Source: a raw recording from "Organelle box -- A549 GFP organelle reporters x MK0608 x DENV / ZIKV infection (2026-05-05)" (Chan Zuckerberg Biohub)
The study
Live A549 human lung adenocarcinoma cells carry one GFP organelle marker and one mCherry virus reporter, and are imaged uninfected or infected with dengue or Zika virus, with MK-0608 (an inhibitor of viral genome replication) or its solvent DMSO.

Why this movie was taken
It is one of 16 fields of well F4 (Zika virus added, DMSO), collected as part of a systematic set; nobody chose it for what it shows. With this marker, uninfected wells with DMSO (F2) or 30 µM MK-0608 (F3) were also filmed. Top left: GFP-TOMM20, mitochondrial outer membrane (maximum projection, perhaps not the cells' whole depth). Top right: label-free phase, one plane. Bottom left: mCherry pAL17, a ZIKV translocation sensor; from general knowledge, not the record, such sensors are anchored in the endoplasmic reticulum and designed to enter the nucleus when cut by the viral protease. Bottom right: merge, GFP green, mCherry magenta. Spinning-disk confocal, 0.353 µm per pixel. Four frames, at 0, 6, 12 and 18 h after the first; filming began a few hours after virus addition, dose not given. Cells can move, divide or detach unseen between frames. Fluorescence has gamma 0.7 and fixed contrast, and can saturate; bleaching, drift and focus are uncorrected.

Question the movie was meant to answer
In a Zika-exposed, vehicle-treated well, do the sensor's distribution, the mitochondria and the cells' appearance change over 18 h, and if so in which cells and when?

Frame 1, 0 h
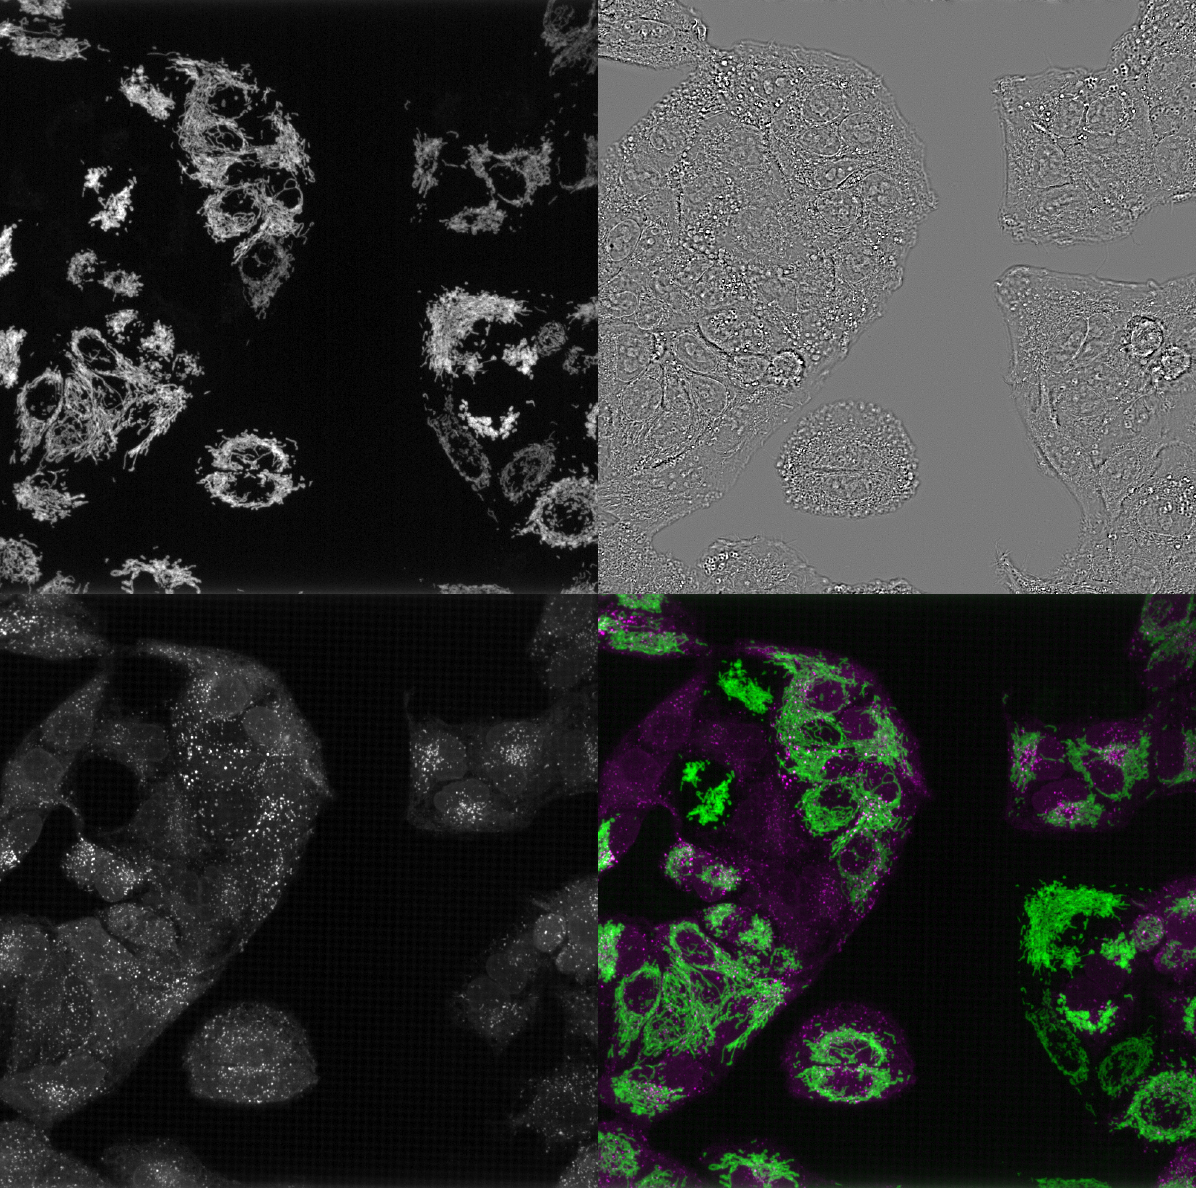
These A549 epithelial cells grow as flat, cohesive islands and report on two things at once. GFP-TOMM20 marks the outer membrane of the mitochondria, a network that constantly fuses, divides and moves along microtubules. The pAL17 sensor reports Zika protease: in general, such sensors stay tethered to the ER, where flaviviruses translate and replicate, until NS2B-NS3 cuts them and a nuclear localization signal carries the fluorescent protein into the nucleus (PMC9640912). With DMSO only, replication is unblocked, so the test is whether, when and in which cells nuclei fill with mCherry, and whether mitochondria or cell health change with it.

Sensor is mostly spread through the cell bodies with bright puncta, and the nuclei stand out no more than in uninfected wells, so I see no convincing cleavage yet. The puncta occur in uninfected cells too and may be mCherry collecting in lysosomes or aggregates. Expression of both markers is a mosaic: some cells make little or no sensor and could not report infection, and others carry sensor but almost no TOMM20, so their mitochondria cannot be judged. Mitochondria form long tubules around the nuclei in many cells, compact clumps in others, including sensor-negative ones, and short, swollen-looking pieces around two nuclei in the right-hand island. Clumps or swelling alone therefore do not signal infection. Most cells are spread and intact; a few are rounded, either dividing or dying. An isolated pair with mirrored mitochondria, divided by a straight boundary, is probably two sister cells.

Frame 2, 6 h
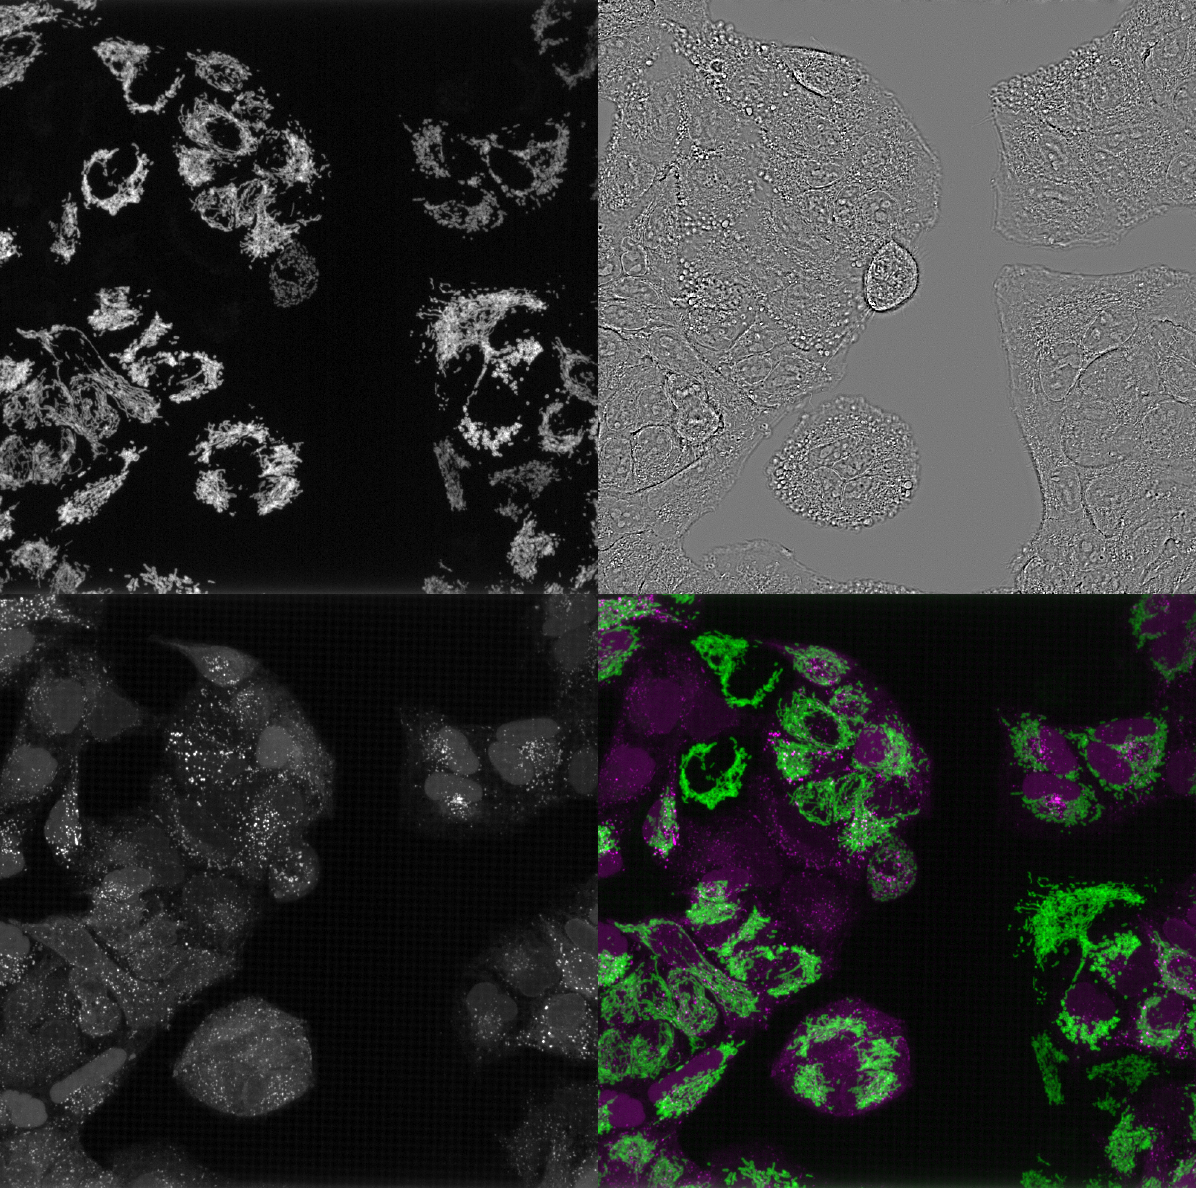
Viral protease is now probably active in a subset of cells. Across the small upper-right group, in several cells at the left edge and lower left of the main island, in at least one on its outer side, and around one nucleus of the right-hand cell with swollen mitochondria, nuclei now stand out above their cytoplasm with mCherry, as expected once NS2B-NS3 frees the sensor from the ER. In the upper-right group most nuclei are nearly three times as bright as the surrounding cytoplasm, up from less than twice at 0 h. Infection looks uneven: other sensor-positive cells, including the isolated group, show no clear nuclear filling. Bright puncta persist, as they do in uninfected wells, so they probably do not report cleavage.

Mitochondria do not follow the sensor neatly. The upper-right group has shorter pieces, but so do some cells without filled nuclei, while a sensor-negative cell went from a compact clump to a ring around its nucleus. Fission cannot yet be pinned on virus.

The cells are dividing. The isolated pair has become four cells, with four mitochondrial masses separated by branching boundaries, so both partners probably divided unseen. The rounded pair in the right-hand island is no longer seen, and spread cells occupy its place, again favouring division over death. A newly rounded cell at the main island's edge has scattered, short mitochondria, fitting mitosis or early detachment.

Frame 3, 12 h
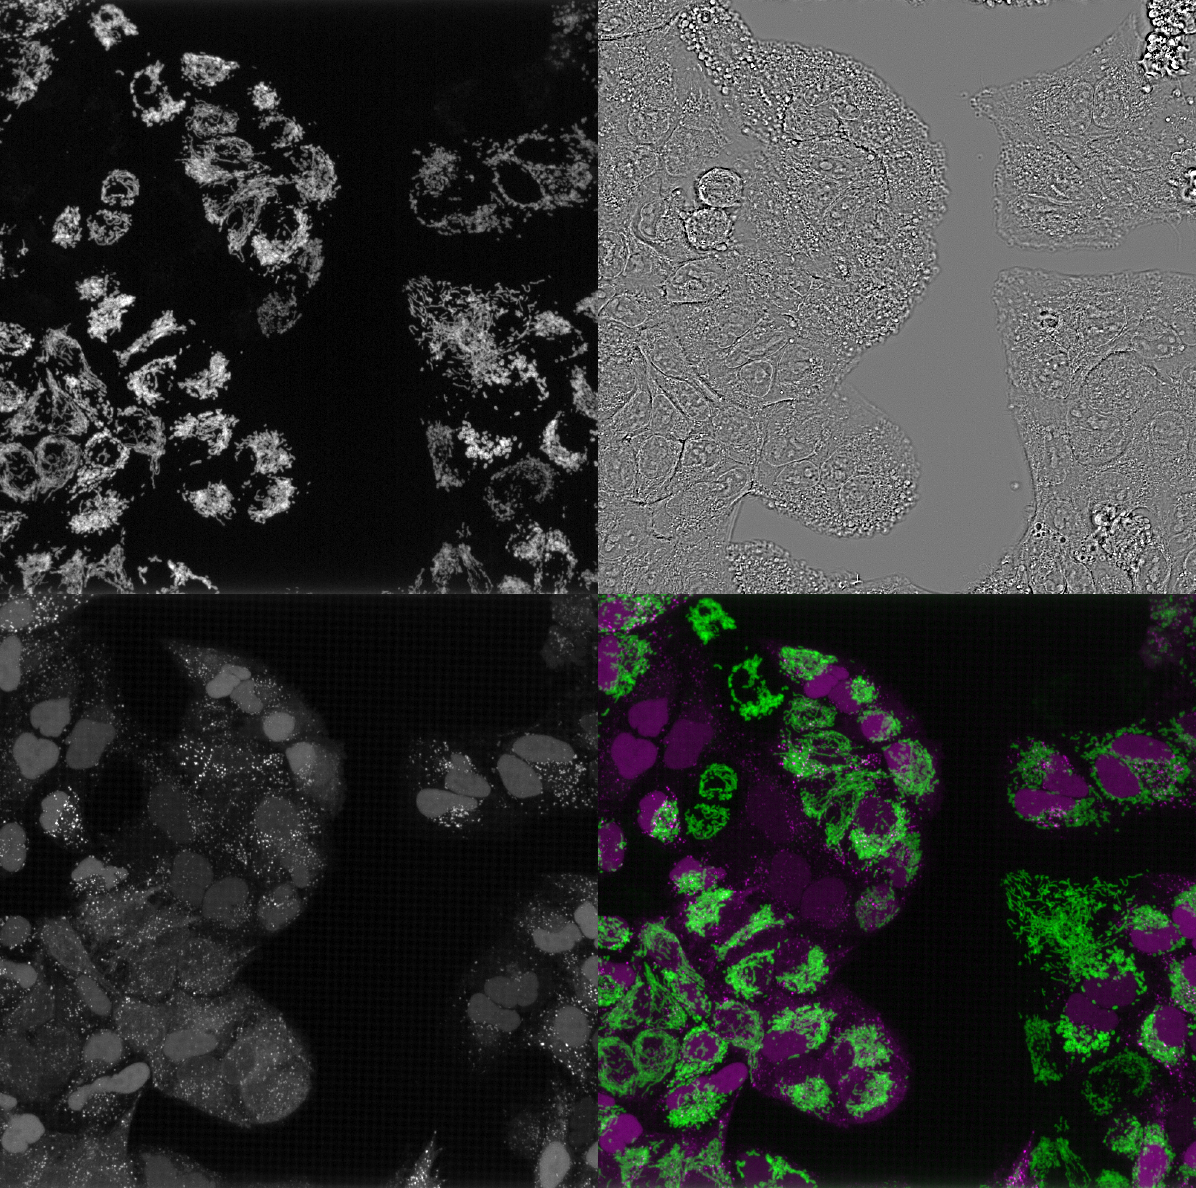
Viral protease activity has probably spread to many more cells, in the largest step so far. mCherry now fills nuclei strongly near the top left, along the main island's outer edge and in the right-hand island, while the upper-right group keeps its filled nuclei. About fifteen nuclei are strongly filled, against five or fewer in uninfected fields at any time, so culture time alone does not explain it. Asynchronous first infections or secondary spread could explain the later cells; the frames cannot separate them. The formerly isolated cells have joined the main island as a lobe: one nucleus there is now clearly brighter than its cytoplasm, while its neighbours keep cytoplasmic sensor, suggesting that related cells differ in when cleavage starts.

The cells still divide. The sensor-negative cell with ringed mitochondria is probably now the adjoining rounded pair, and two spread cells with similarly dim TOMM20 replace the rounded edge cell, favouring mitosis over detachment.

Mitochondria still do not track the sensor. In the right-hand island the short, swollen-looking pieces beside two filled, lobed nuclei were already there at 0 h, before any clear cleavage, so the swelling did not follow it. Other filled-nucleus cells keep tubules, and a large neighbour with little sensor has spread its network. Refractile clumps at the right edge and a vacuolated patch at lower right may be dying cells or debris, not clearly virus-driven; an uninfected field also has a vacuolated patch.

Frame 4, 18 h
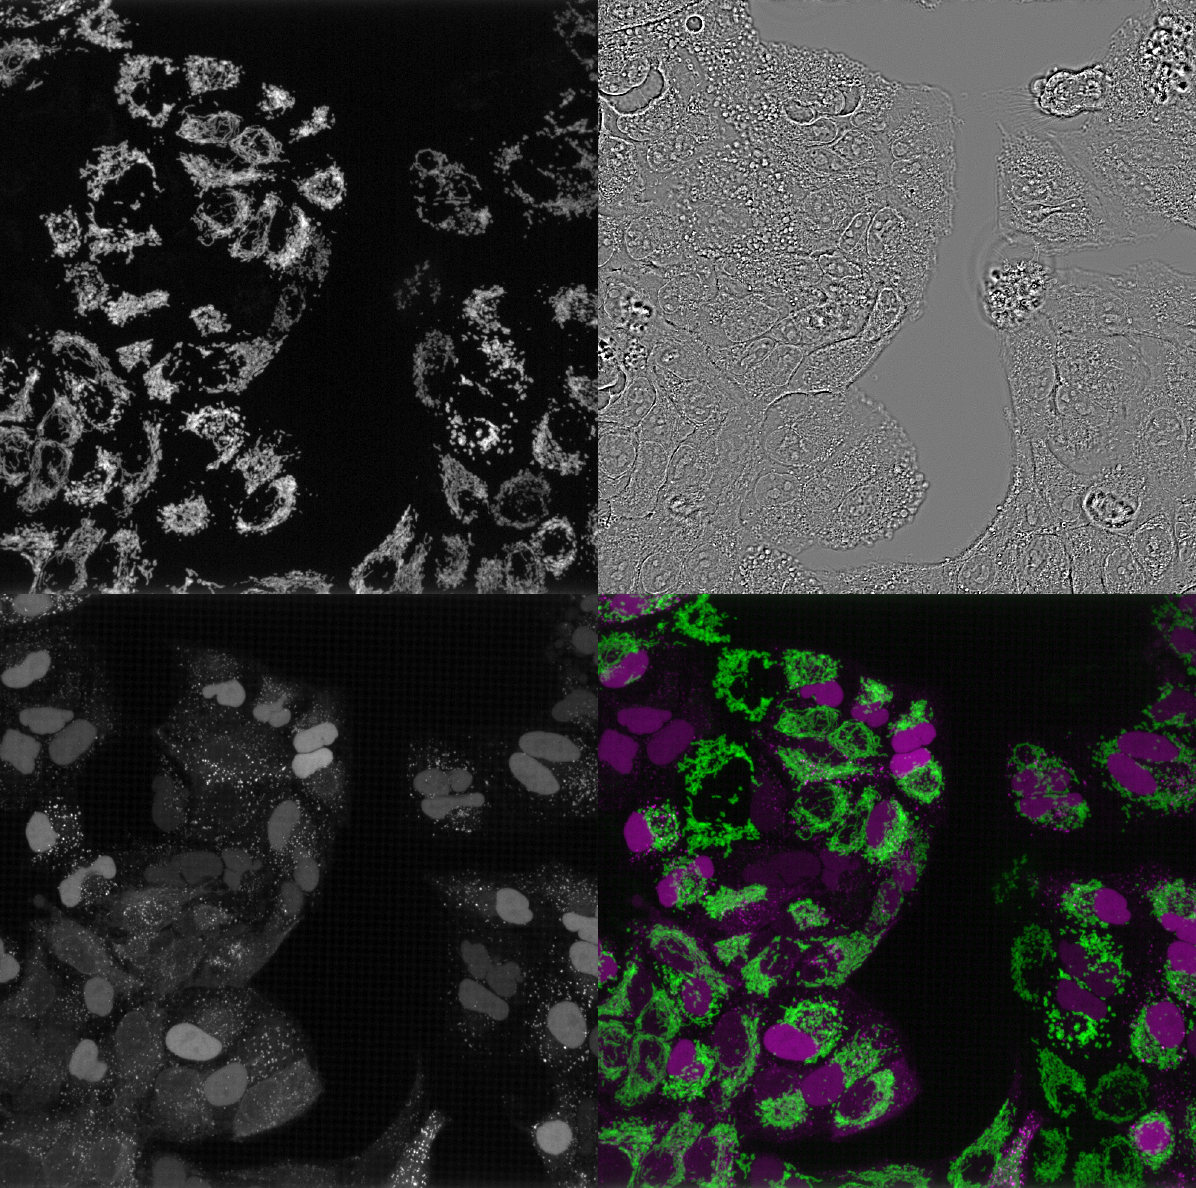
Zika protease activity is probably building in cells that were already cleaving the sensor more than reaching many new ones. Filled nuclei are brighter, above all an adjacent pair at the main island's outer edge, while the number of strongly filled nuclei has changed little. In the lower lobe, the nucleus that stood out at 12 h is now one of the brightest and a second has filled, while a neighbour keeps mostly cytoplasmic sensor. Spread remains incomplete, since several lower-left cells still show little nuclear filling.

Mitochondria still follow the sensor poorly. The right-hand cell with lobed nuclei has more scattered, rounded fragments, but they began rounded at 0 h. Some lobe cells look shorter in their tubules, other filled-nucleus cells keep networks, and cytoplasmic-sensor cells at lower left keep long tubules. Uninfected cells span much the same shapes, so infection-related fission is possible but not shown. Zika fragmented mitochondria in retinal cells by 48 h (PMC7381349). Several filled nuclei are kidney-shaped or lobed, perhaps indented by replication membranes, which cluster on one side of the nucleus in Zika-infected A549 cells (PMC13288479), though crowding could do the same.

The rounded sensor-negative pair has flattened, supporting division. A new granular refractile body with faint TOMM20 at the right-hand island's edge suggests death. A second, two-lobed and with retraction fibres, lies where cells with neither marker had been spread; it could be dying or finishing division. Neither is clearly tied to infection.

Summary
A549 cells carry GFP-TOMM20 on mitochondria and the pAL17 sensor, which in general stays on the ER until Zika NS2B-NS3 cuts it and mCherry enters the nucleus. With only DMSO, replication is unblocked. At 0 h the sensor was cytoplasmic and punctate, with no convincing cleavage. By 6 h nuclei stood out in the upper-right group and some main-island cells; by 12 h many more had filled, including one in the lower lobe; by 18 h filled nuclei were brighter and a second lobe nucleus had joined them, but few others were new. Other cells still kept mostly cytoplasmic sensor, so infection or its timing probably varies between cells; staggered first infections and secondary spread cannot be separated.

Mitochondria varied from the start, from long tubules to compact clumps and swollen pieces, and some cells had too little TOMM20 to judge. By 18 h some filled-nucleus cells held short or rounded pieces, but others kept tubules. Cells continued to divide: the isolated pair became four by 6 h, and rounded cells were followed by spread pairs. Refractile bodies appeared at 12 and 18 h, suggesting some death, though one may be a dividing cell.

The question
Largely answered for the sensor. Its redistribution is clear: absent or unconvincing at 0 h, present in a subset at 6 h, widespread at 12 h and stronger but incomplete at 18 h. Another field of this well fills over the same period, whereas three uninfected fields, two with DMSO and one with MK-0608, keep cytoplasmic, punctate sensor throughout, which argues against drift with culture time. This fits viral protease activity. Infected cells given MK-0608 were not available, so dependence on genome replication is untested, and leakage in individual dying cells is not excluded. Mitochondrial change is not established: the rounded pieces in the right-hand lobed-nucleus cell were already there at 0 h, the lobe's shortening is slight, and mitochondrial shape near filled nuclei overlaps that in uninfected wells. Appearance also changes, with kidney-shaped or lobed nuclei by 12 to 18 h and refractile bodies, but its viral cause is unproven. Sensor-negative cells cannot report infection.

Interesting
1. In the right-hand island, two neighbouring nuclei with swollen mitochondria around them from 0 h fill with mCherry, one more clearly by 6 h and both by 12 h, and become lobed at 12 and 18 h. This could be a cell with two nuclei, or two cells, whose nuclei are deformed by replication compartments, or cells that were already stressed or had failed to divide. Confidence: moderate for the shape, low for the cause. Test: image a DNA dye and membrane marker every 10 minutes, then stain for NS3 and lamin.

2. Large clear crescents lie beside kidney-shaped, filled nuclei in the upper main island at 18 h in phase, and none were evident in three uninfected fields at that time. They may be swollen ER or endosomes, or gaps between cells. Confidence: low. Test: ER and endosome markers, with electron microscopy, in infected and uninfected wells.

3. The large sensor-poor cell with a spread mitochondrial network at 12 h is missing at 18 h, when a refractile body with faint TOMM20 sits nearby. It may have died, infected but unable to report it, or moved. Confidence: low. Test: faster imaging with a death dye, then viral antigen staining.

